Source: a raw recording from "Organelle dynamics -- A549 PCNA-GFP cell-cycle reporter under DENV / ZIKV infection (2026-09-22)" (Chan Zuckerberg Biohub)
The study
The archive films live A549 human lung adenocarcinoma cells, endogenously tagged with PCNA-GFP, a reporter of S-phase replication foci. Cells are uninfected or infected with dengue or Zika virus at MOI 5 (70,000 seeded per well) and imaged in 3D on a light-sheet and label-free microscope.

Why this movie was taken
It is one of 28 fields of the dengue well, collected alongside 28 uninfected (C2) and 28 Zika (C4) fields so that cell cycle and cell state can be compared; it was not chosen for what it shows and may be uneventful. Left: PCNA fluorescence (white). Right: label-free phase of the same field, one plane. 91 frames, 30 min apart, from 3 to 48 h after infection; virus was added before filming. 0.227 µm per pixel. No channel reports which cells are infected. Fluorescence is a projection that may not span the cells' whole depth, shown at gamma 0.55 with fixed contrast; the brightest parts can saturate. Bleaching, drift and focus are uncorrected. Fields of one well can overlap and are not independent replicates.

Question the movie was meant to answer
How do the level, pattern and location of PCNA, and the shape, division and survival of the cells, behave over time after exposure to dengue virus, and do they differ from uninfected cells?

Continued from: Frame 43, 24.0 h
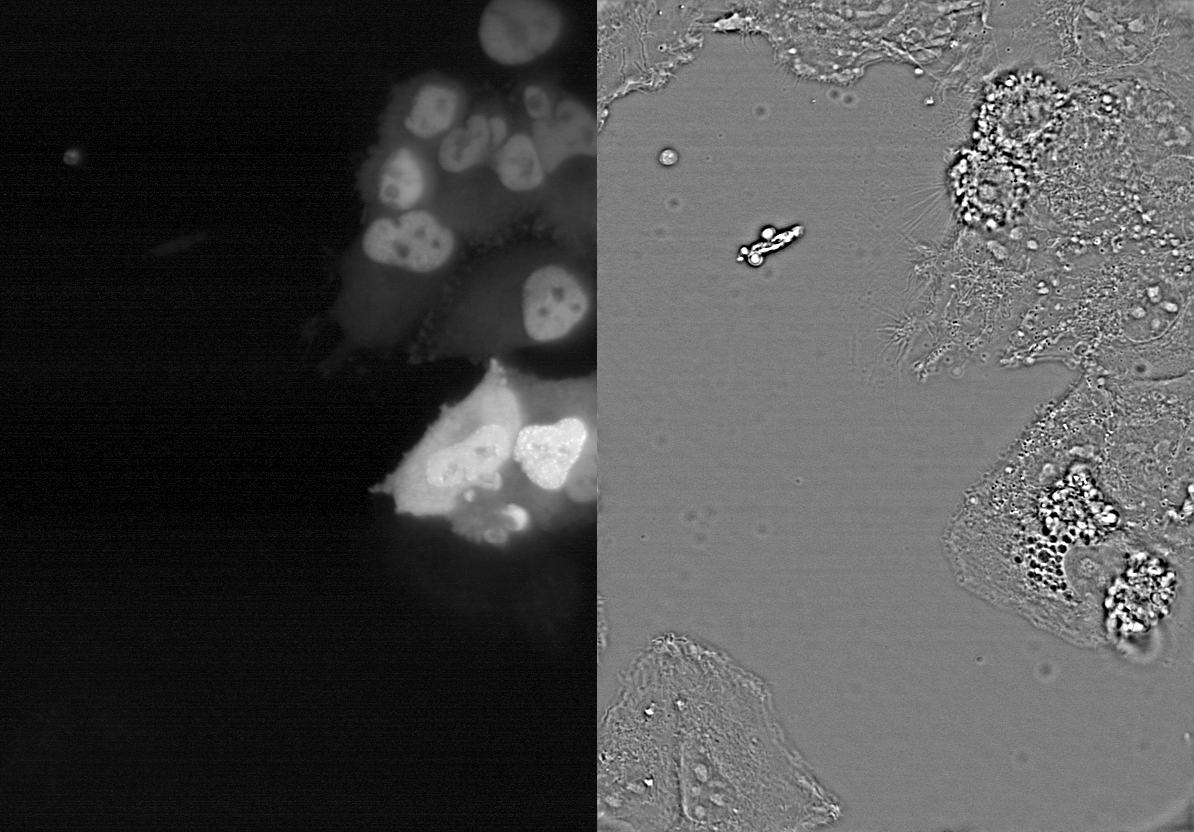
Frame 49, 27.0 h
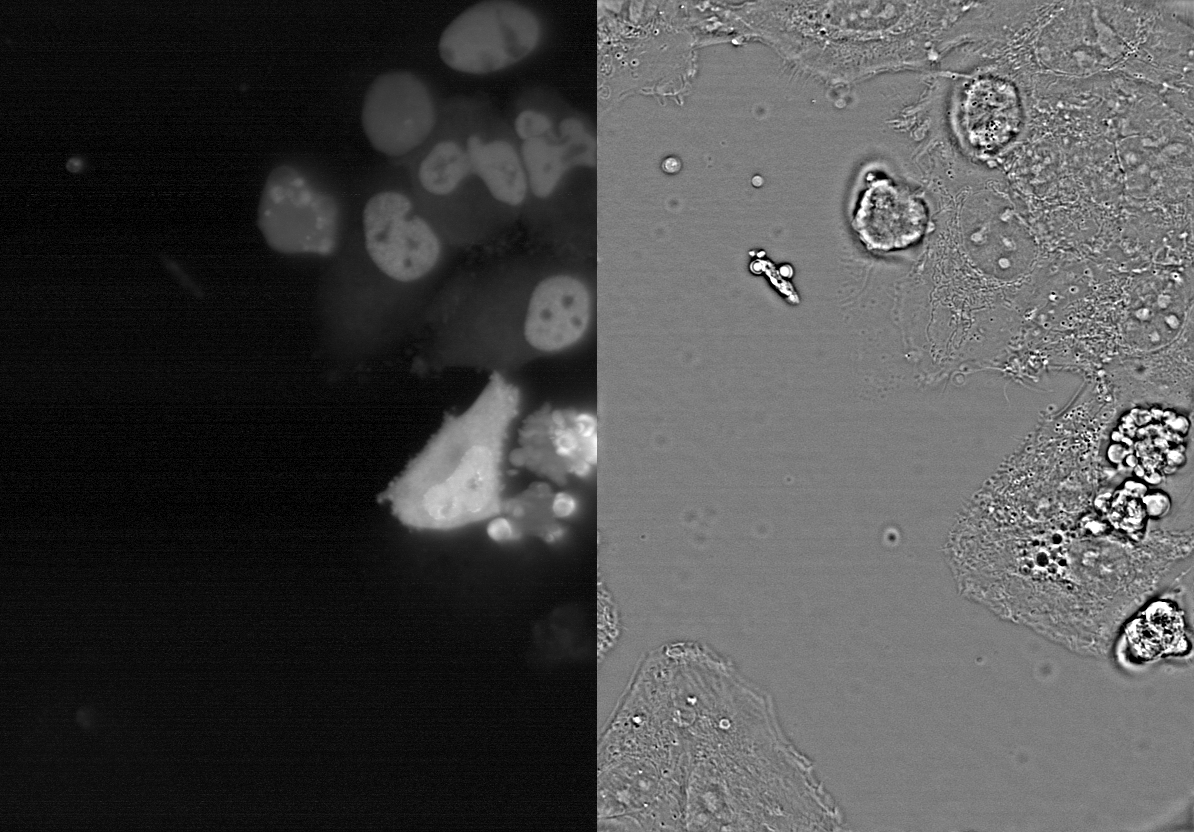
The deaths now run to completion and spread to a cell that was still replicating. In the upper island, both contracted cells were dying: by 24.5 h their PCNA-positive nuclei break into bodies, and by 25 h they are small blebbed remnants. From about 26 h they become smoother and rounder, and PCNA in the upper one evens out by 27 h. Loss of internal compartments, perhaps early secondary necrosis, would explain this.

In the lower island, the second whole-cell-bright cell keeps only small foci at 24.5-25 h, then regains strong, coarse ones at 25.5-26 h. About 14 h into its S phase these could be late-S replication or clamps held at stressed or damaged DNA. By 26.5 h its nucleus has condensed and its cytoplasm retracted; at 27 h it is fragmented, an apoptosis-like sequence within an hour.

The first bright cell stays spread, almost without foci. The vacuolated cell and the lobed-nucleus cells also survive, so these abnormalities have not yet predicted death.

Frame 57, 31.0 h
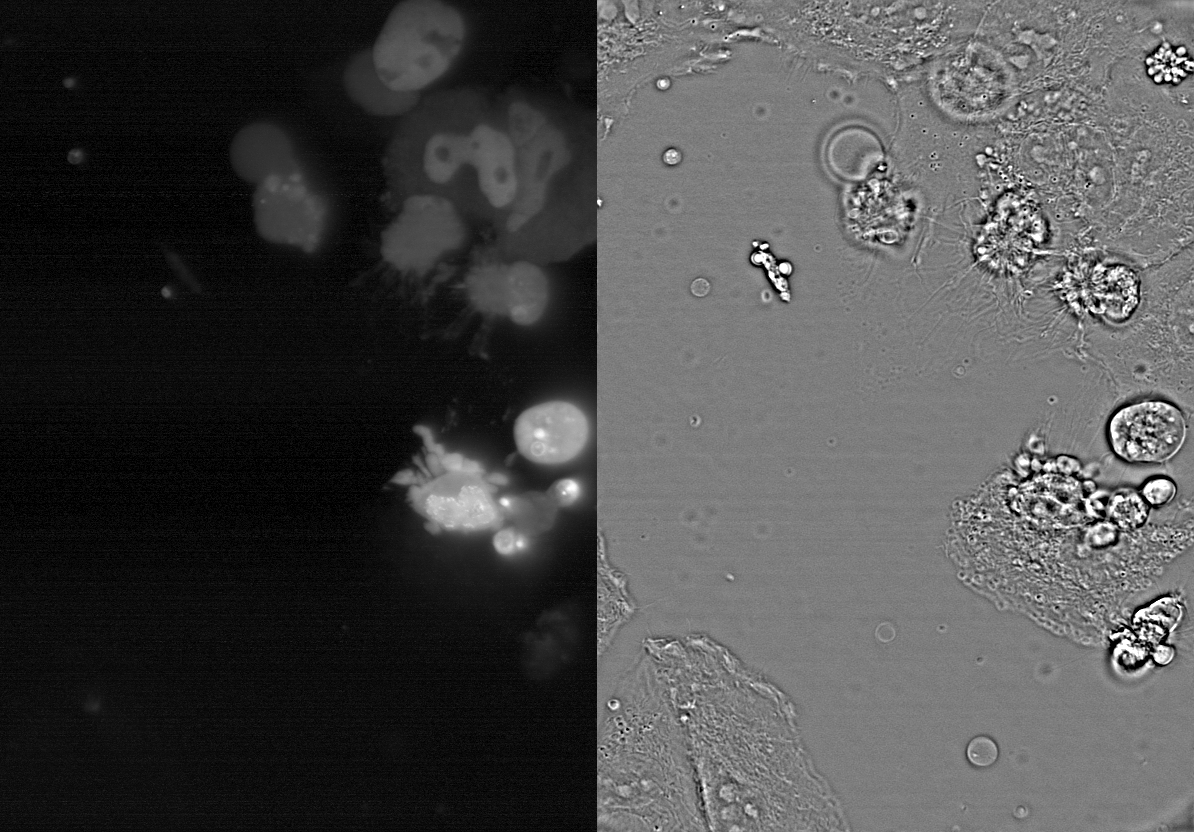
A second pair of sister cells now dies almost together. In the upper island, the central cell condenses its nucleus as it contracts by 29.0 h, and its right-hand sister from the 9.0 h division follows by 29.5 h, just as the 7.5 h sisters had contracted within the same half hour. Both had begun S phase at 13-16 h, lost their strong foci within hours and never reached mitosis, so they die with replication apparently unfinished. Their PCNA first collects in crescents or lobes, then evens out by 30.5-31 h, consistent with loss of the nuclear barrier. The first whole-cell-bright cell is still spread at 30.5 h, but by 31 h it has retracted into blebs around a condensed nucleus, some hours after ending S phase.

Older remnants swell: one grows a clear PCNA-containing bleb, and the second bright cell becomes a smooth sphere. This supports secondary necrosis, though the retained PCNA argues against complete membrane rupture.

One lobed nucleus loses PCNA contrast from 29.5 h while cytoplasmic signal rises in its still-spread cell; nuclear-envelope leakage is plausible. The vacuolated cell loses most of its vacuoles and survives. Infection as the cause remains unproven.

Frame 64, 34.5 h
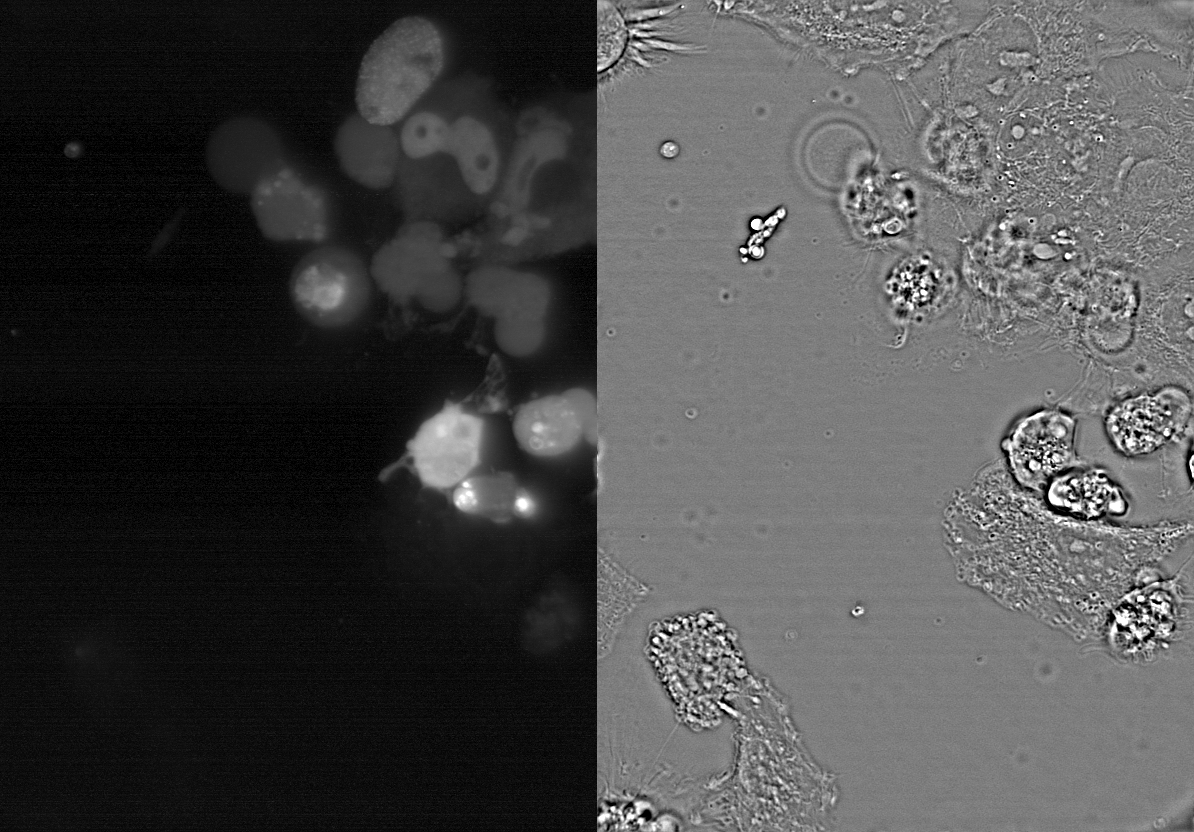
Dying cells here progress from fragmentation to loss of internal compartments, while some survivors still cycle. The first whole-cell-bright cell breaks into a compact, blebbed cluster by 31.5-32 h; its PCNA then evens out and its outline smooths by 34-34.5 h, an apoptosis-like form passing into probable secondary necrosis within about 3.5 h. The upper-island corpses also swell, lose phase contrast and dim, fitting water entry and gradual leakage.

The uppermost nucleus turns from smooth to finely speckled at 33.0-33.5 h. It had ended an S phase at about 13.5 h and shows no mitosis since, so a normal new S phase is doubtful; partial re-replication or clamps loaded for DNA repair would also speckle it.

In the lower-left group, a low-signal cell rounds on retraction fibres at 33.0 h and by 33.5 h is two cells joined by a narrow bridge, so it has divided; one daughter respreads while the other keeps blebbing to 34.5 h. Its vesicle-laden neighbour retracts at 34.0 h and appears as a blebbing mass by 34.5 h, probably dying. Another low-signal cell rounds at the upper edge at 34.5 h, suggesting mitosis. The lobed nuclei persist without condensing.

A round PCNA-positive body passes over the lower-left group at 33.0 h and settles beside the upper island by 33.5 h, so it is a drifting dead cell, not a new local death.

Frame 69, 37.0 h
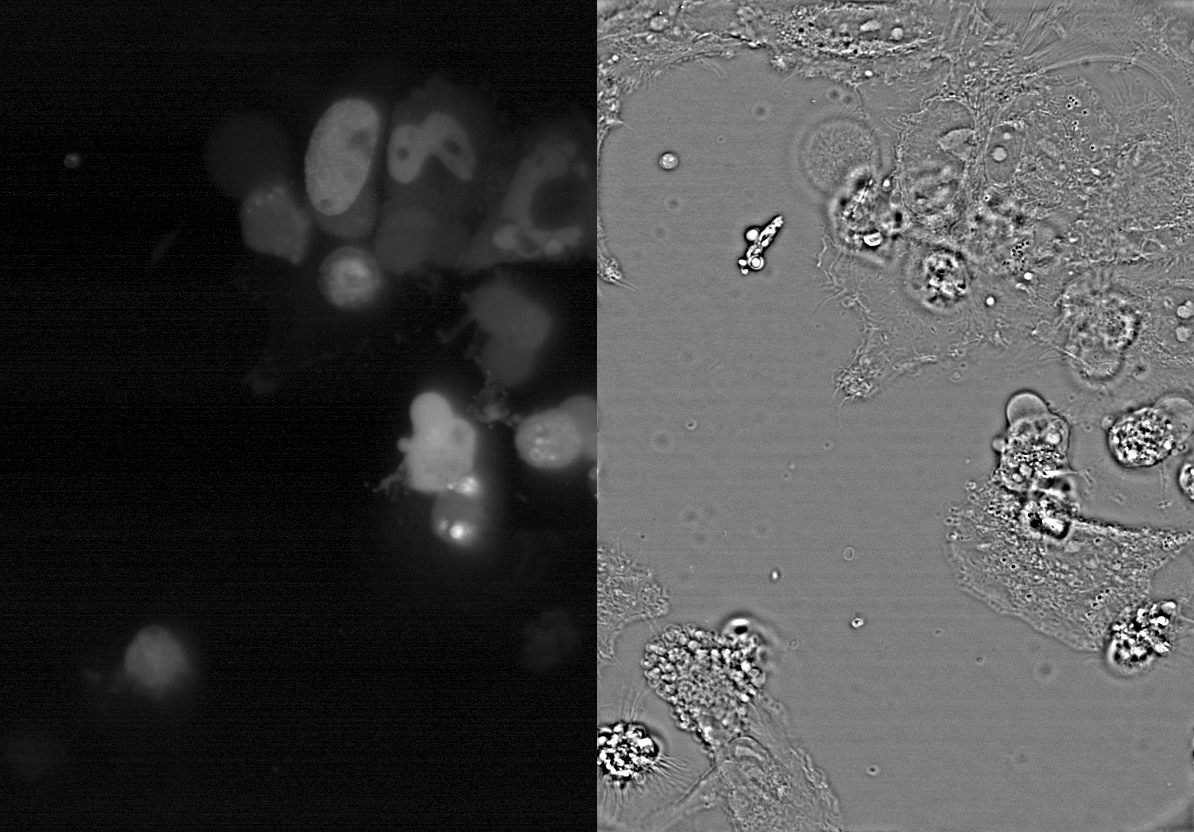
A surviving cell is migrating while its nucleus carries fine PCNA speckles. They are clearest to about 35.5 h and fade from 36 h, only faint grain remaining at 37 h, as the nucleus moves toward the open substrate and past the corpses. From 35.5 h a lamella spreads beyond the corpses, probably from this same cell: actin-driven protrusion first, then the nucleus pulled along. The round PCNA-positive corpse shifts out and back, so it is loosely attached.

At the upper edge, the rounded low-signal cell flattens by 35-35.5 h, favouring mitosis over death, although daughters are not resolved. In the lower-left group, one daughter of the 33 h division is spread, with a visible nucleus by about 35 h, while the other keeps blebbing; prolonged cortical contractility after a difficult cytokinesis, or stress, would explain the difference. The vesicle-laden neighbour is by 35 h a blebbing corpse left on retraction fibres. A PCNA-positive corpse with a pale, ragged, PCNA-lined bleb settles on the blebbing daughter by 35 h, probably from elsewhere.

The first whole-cell-bright corpse inflates a smooth, PCNA-filled bleb by 36.5-37 h, and upper-island corpses dim further, continuing probable secondary necrosis. The lobed nuclei change shape but retain nucleolar shadows and do not condense.

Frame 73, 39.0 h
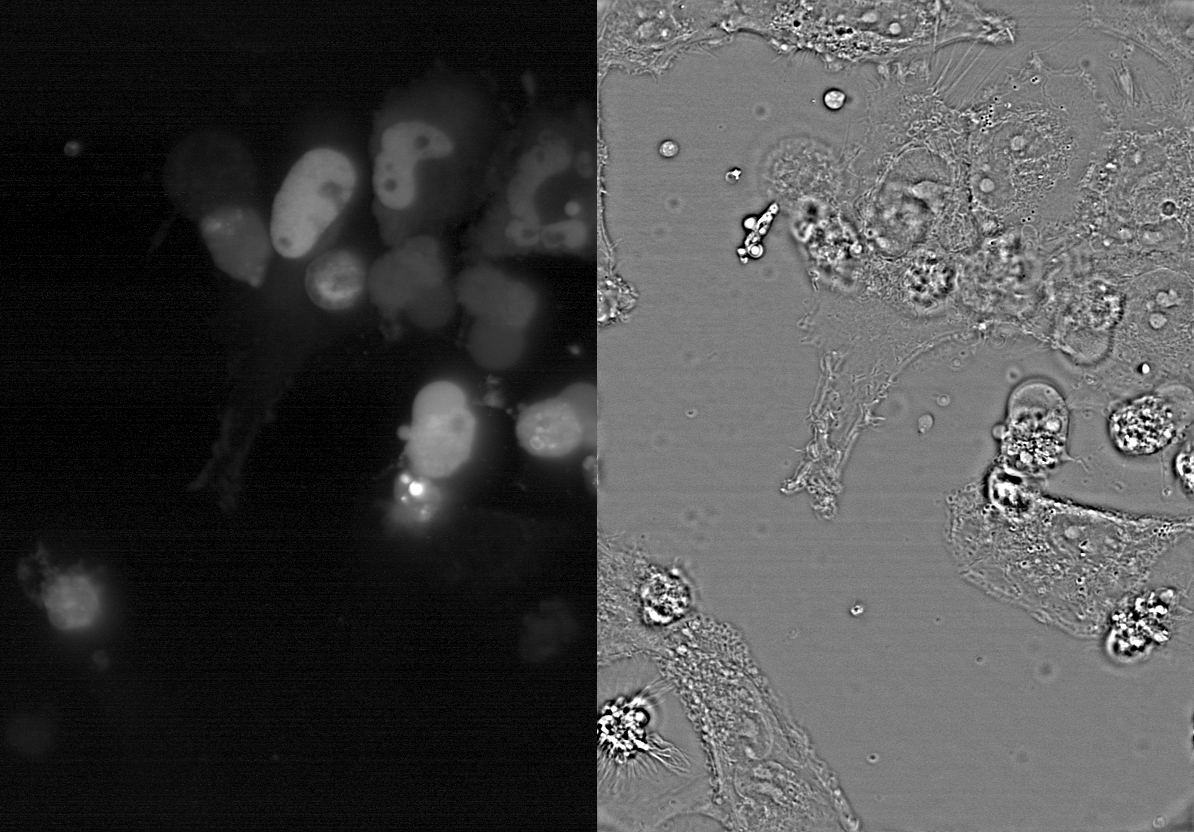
The surviving migratory cell keeps advancing while its replication-like speckles disappear and its PCNA level climbs. Its nucleus is faintly grained at 37.0-37.5 h and even by 38.0-39.0 h, while nuclear PCNA rises by about 40% in two hours. The speckles lasted only a few hours and never coarsened into late-S clumps, unlike the S phase this nucleus ended at about 13.5 h; a brief, partial re-replication or a repair response fits better than a full new S phase. Its lamella lengthens into a narrow, ragged-tipped protrusion, and its nucleus follows toward the open substrate. Faint PCNA in that protrusion, toward this nucleus, supports its origin in this cell; actin probably drives the extension.

In the lower-left group, the blebbing daughter's surface flattens from 37.5 h, leaving a spread, finely granular cell by 38.5-39.0 h as the PCNA-positive corpse moves off. Recovery after a difficult division is likely, some 5 h after its sister respread.

Upper-island corpses swell into rounded lobes, continuing secondary necrosis. The lobed nuclei remain uncondensed.

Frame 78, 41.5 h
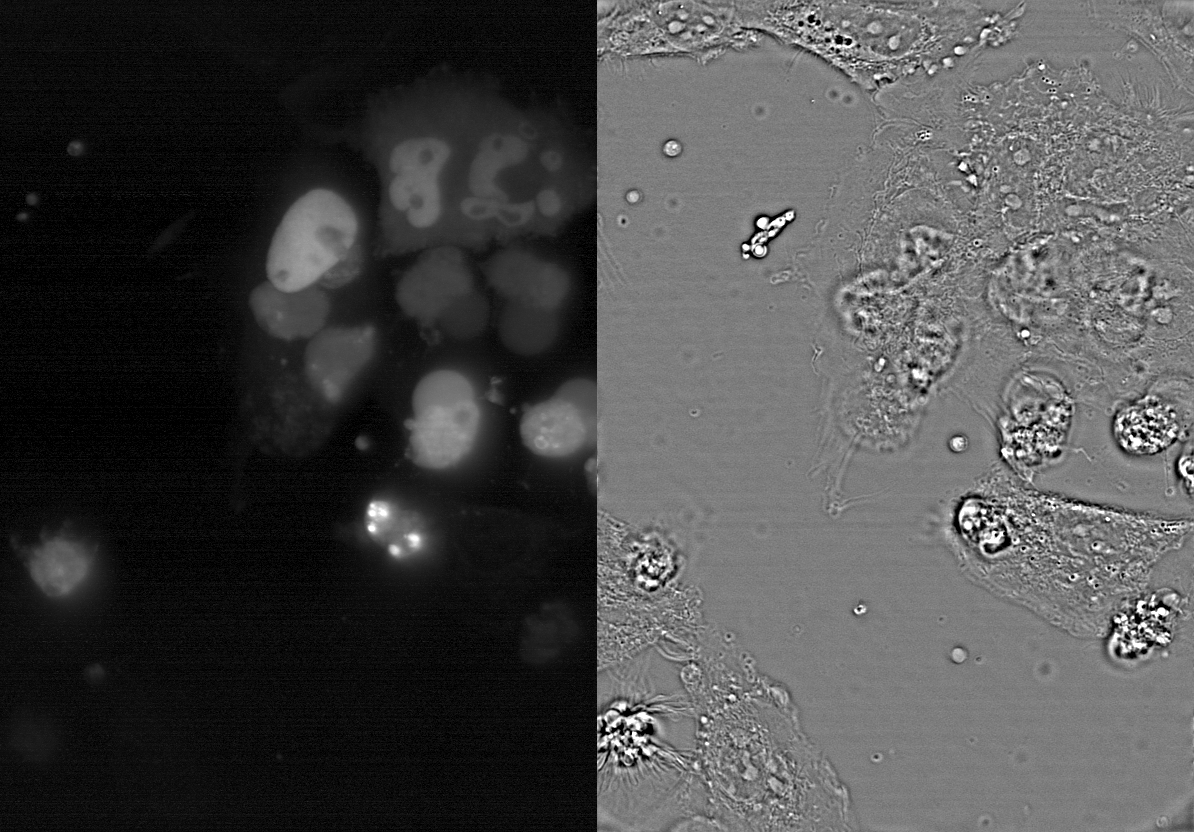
The migratory cell survives and spreads without dividing, and I see no new death in this interval. Its PCNA stays even, with nucleolar shadows intact, and has brightened by about half since 37 h. About 3.5 h after its speckles vanished it is still not mitotic, and it has shown no division since its S phase ended near 13.5 h, so a prolonged G2 or arrest is likely. PCNA protein normally accumulates toward G2, which would fit, though focus or shape changes could add to the rise. Its long protrusion narrows to a thin, still-anchored tip by 41 h while the cell broadens along the open substrate. Corpses reposition around its nucleus, probably dragged or carried on its surface.

Cytoplasmic PCNA now appears continuous between the two lobed-nucleus cells, where a darker gap remained at 41.0 h, and together they show one rounded outline. Cytoplasmic merging is possible, but overlap would look similar. The left nucleus stays brighter than the right, which a leaky right envelope could explain. The right nucleus is curved, with several small satellite bodies, supporting severe nuclear malformation without apoptotic condensation.

In the lower island, the corpse with condensed, bright fragments moves onto the formerly vacuolated spread cell by 41 h; engulfment is unproven.

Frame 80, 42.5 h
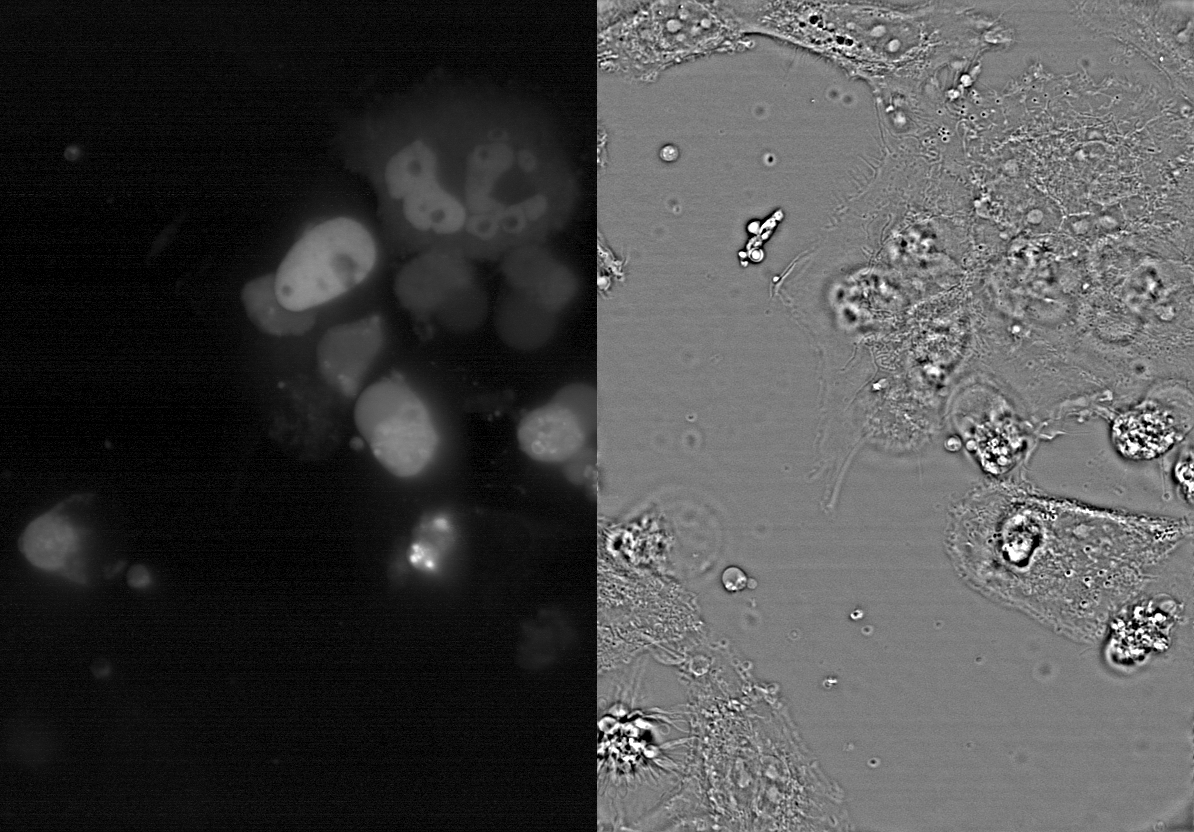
The surviving migratory cell stops advancing and appears to draw back part of its free margin, with no sign of mitosis. By 42.5 h fine fibres remain along the open substrate, probably adhesions left as contractility outpaces protrusion, and its nucleus has turned and shifted a few micrometres back toward the island. PCNA stays even about 4.5 h after the speckles faded, so a long G2 or arrest remains likely.

The lobed nuclei draw together: the left one's lower lobe reaches the edge of the curved right nucleus, within apparently continuous cytoplasmic PCNA. This supports a shared cytoplasm, by fusion or regressed division, but overlap is not excluded.

In the lower island, the corpse with condensed PCNA fragments moves inward from the spread cell's edge as its lamella spreads beyond it. Rearward transport on the surface or engulfment would fit. At the lower-left island, the resting corpse again shows its large pale, PCNA-lined bleb. It has carried this since it settled at 35 h, so the changing view is probably rotation of a loosely attached, already swollen corpse, not new water entry. I see no new death.

